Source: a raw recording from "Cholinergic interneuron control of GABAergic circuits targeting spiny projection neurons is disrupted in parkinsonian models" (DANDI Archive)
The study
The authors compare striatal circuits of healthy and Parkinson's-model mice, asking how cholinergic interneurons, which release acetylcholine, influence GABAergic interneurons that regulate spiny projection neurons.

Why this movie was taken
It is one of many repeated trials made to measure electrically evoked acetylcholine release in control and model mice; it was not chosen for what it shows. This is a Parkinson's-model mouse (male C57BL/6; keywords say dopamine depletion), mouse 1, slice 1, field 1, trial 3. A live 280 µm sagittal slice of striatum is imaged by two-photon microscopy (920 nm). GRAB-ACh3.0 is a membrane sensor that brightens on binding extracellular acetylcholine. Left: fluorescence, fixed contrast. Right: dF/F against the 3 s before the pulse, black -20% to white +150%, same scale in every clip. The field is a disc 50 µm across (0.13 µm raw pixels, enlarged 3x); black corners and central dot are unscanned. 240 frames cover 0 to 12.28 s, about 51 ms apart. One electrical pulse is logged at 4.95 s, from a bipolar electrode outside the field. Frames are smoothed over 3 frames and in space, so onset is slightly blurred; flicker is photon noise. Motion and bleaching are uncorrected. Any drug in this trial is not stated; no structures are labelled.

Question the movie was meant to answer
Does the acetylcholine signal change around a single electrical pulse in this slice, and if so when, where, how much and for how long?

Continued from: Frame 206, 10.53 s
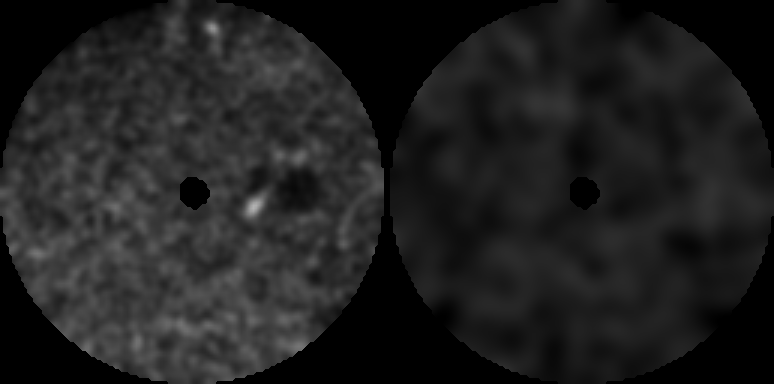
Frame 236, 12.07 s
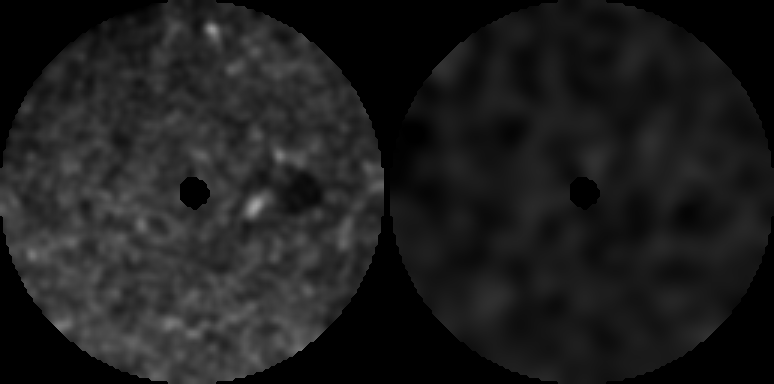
The neuropil stays at rest through 12.07 s, about 7 s after the pulse, with no further acetylcholine release. GRAB-ACh3.0 averages 2-5% below baseline and ends slightly lower than at 10.53 s. Small patches, including one beside the unscanned dot at 12.07 s, do not persist between sampled moments. A slow, slight loss like this suits mild bleaching better than a cholinergic pause, though a small fall in tonic release would look the same. The small event near 8.2 s is not repeated.

The pulse therefore triggered one field-wide volley that peaked within about 0.1 s, halved in another 0.25 s and was within a few per cent of rest by about 1.2 s, leaving a faint tail for 2-3 s. Dopamine-depleted cholinergic axons here can still release strongly together, and clearance removes most of that signal quickly. In other work, M4 autoreceptor function on cholinergic interneurons is reduced after dopamine loss (cited in PMC11578179); whether release or its restraint is altered here needs control slices and known drug conditions. The GABAergic interneurons' response is not measured.

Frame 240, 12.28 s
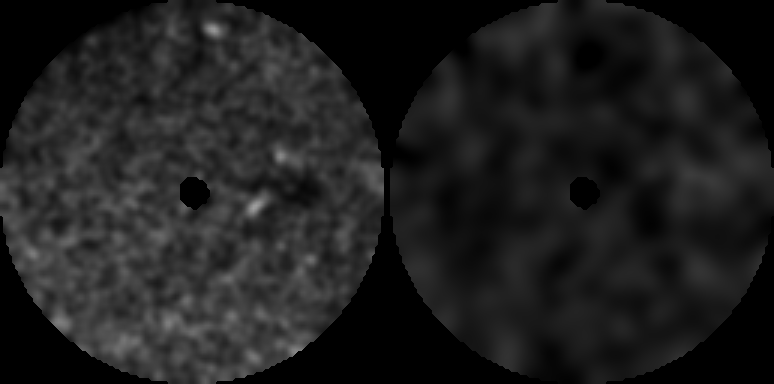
The neuropil ends the recording at rest, about 7.3 s after the pulse, with no further acetylcholine volley. GRAB-ACh3.0 remains 3-5% below baseline on average. Its mottling coarsens at 12.28 s, probably because the last frame has fewer scans to average, so that is not renewed release.

The dark profile flickers in these last scans, dimmer than usual at 12.18 s and about 10% above baseline at 12.28 s, when it also looks partly filled. Noise weighs heavily where resting fluorescence is so low, and a swing in both directions within 0.1 s suits it better than local release or a focal shift. The bright spots keep their places, so there is no clear sideways drift.

These last moments leave the slight late deficit unresolved: mild bleaching or slightly lower tonic acetylcholine would look alike.

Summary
Cholinergic interneurons supply most striatal acetylcholine through dense, overlapping axons, and acetylcholinesterase clears it quickly. Until the pulse, the neuropil showed no release above noise in GRAB-ACh3.0, only an even 5% dimming over the first 1.5 s that looks like bleaching. Asynchronous or tonic release could have gone unseen.

The logged pulse at 4.95 s triggered one synchronous release, probably by exciting the axons directly. The signal first rose at 4.88 s, a label blurred by time smoothing, and peaked at a field average of about 131% above baseline at 5.04 s. The rim lagged by about one scan, as spiral scanning would produce and as a control mouse also shows, so no spreading wave is implied.

Decline began by 5.09 s. The signal averaged 106% at 5.14 s, 77% at 5.24 s, 33% at 5.50 s and 8% at 5.91 s. A faint tail of 4-5% lasted to about 7 s. Enzymatic clearance probably removed free transmitter sooner, with sensor unbinding setting much of the visible pace. Near 8.2 s, with no logged pulse, a second and much smaller field-wide rise reached about 8%. Nothing comparable followed through 12.28 s.

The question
Yes: the acetylcholine signal changes clearly around the pulse. It rises across essentially the whole 50 µm field, more weakly in a few patches. It peaks within about 0.1 s at about 131% (only a sixth of the field touches the display limit), halves in another 0.25 s, decays with a time constant near 0.3 s and is within a few per cent of rest by 1.2 s. Frames 4.88-5.04 s show the rise, and 5.09-6.4 s the fall.

Smoothing blurs the onset: with it undone, most of the rise is present in the first scan after the pulse, about 30-35 ms. Single trials from two control mice peaked at about 55% and 95%, and two other model trials at about 87% and 93%. These few trials, with unstated drugs and unknown sensor expression, cannot show what dopamine depletion changed.

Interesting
1. Tissue opposite the dark profile matches its surroundings at rest but gains only about a quarter to a third as much fluorescence. It may be a cell or process with intracellular or unresponsive fluorescence. The weak response is fairly certain; its identity is not. Repeated trials, saturating acetylcholine and a cell marker would test this. The dark profile's weak change is partly the map's damping of dim tissue.

2. The main decay keeps one rate down to about 8%, then a 4-5% tail persists for 1-2 s, strongest where the volley response was strongest and nearly absent in unresponsive tissue. This suggests a little residual or asynchronous acetylcholine, or slow sensor, with moderate confidence; there is no clear undershoot, and a brief cholinergic pause could be hidden. Inhibiting acetylcholinesterase prolongs such signals in other slices (PMC13449880). Brief acetylcholine puffs and simultaneous recordings from cholinergic interneurons would separate clearance, sensor kinetics and firing.

3. Near 8.2 s the whole field rises to about 8% within 0.15 s and decays with a time constant of 0.2-0.25 s, much like the evoked response. The rise itself is well above noise. A small spontaneous release shared by several interneurons is the likeliest cause, with moderate confidence, since one event cannot exclude an illumination or focus change. Longer unstimulated recordings, with and without tetrodotoxin or a muscarinic antagonist that blocks the sensor, would test it.

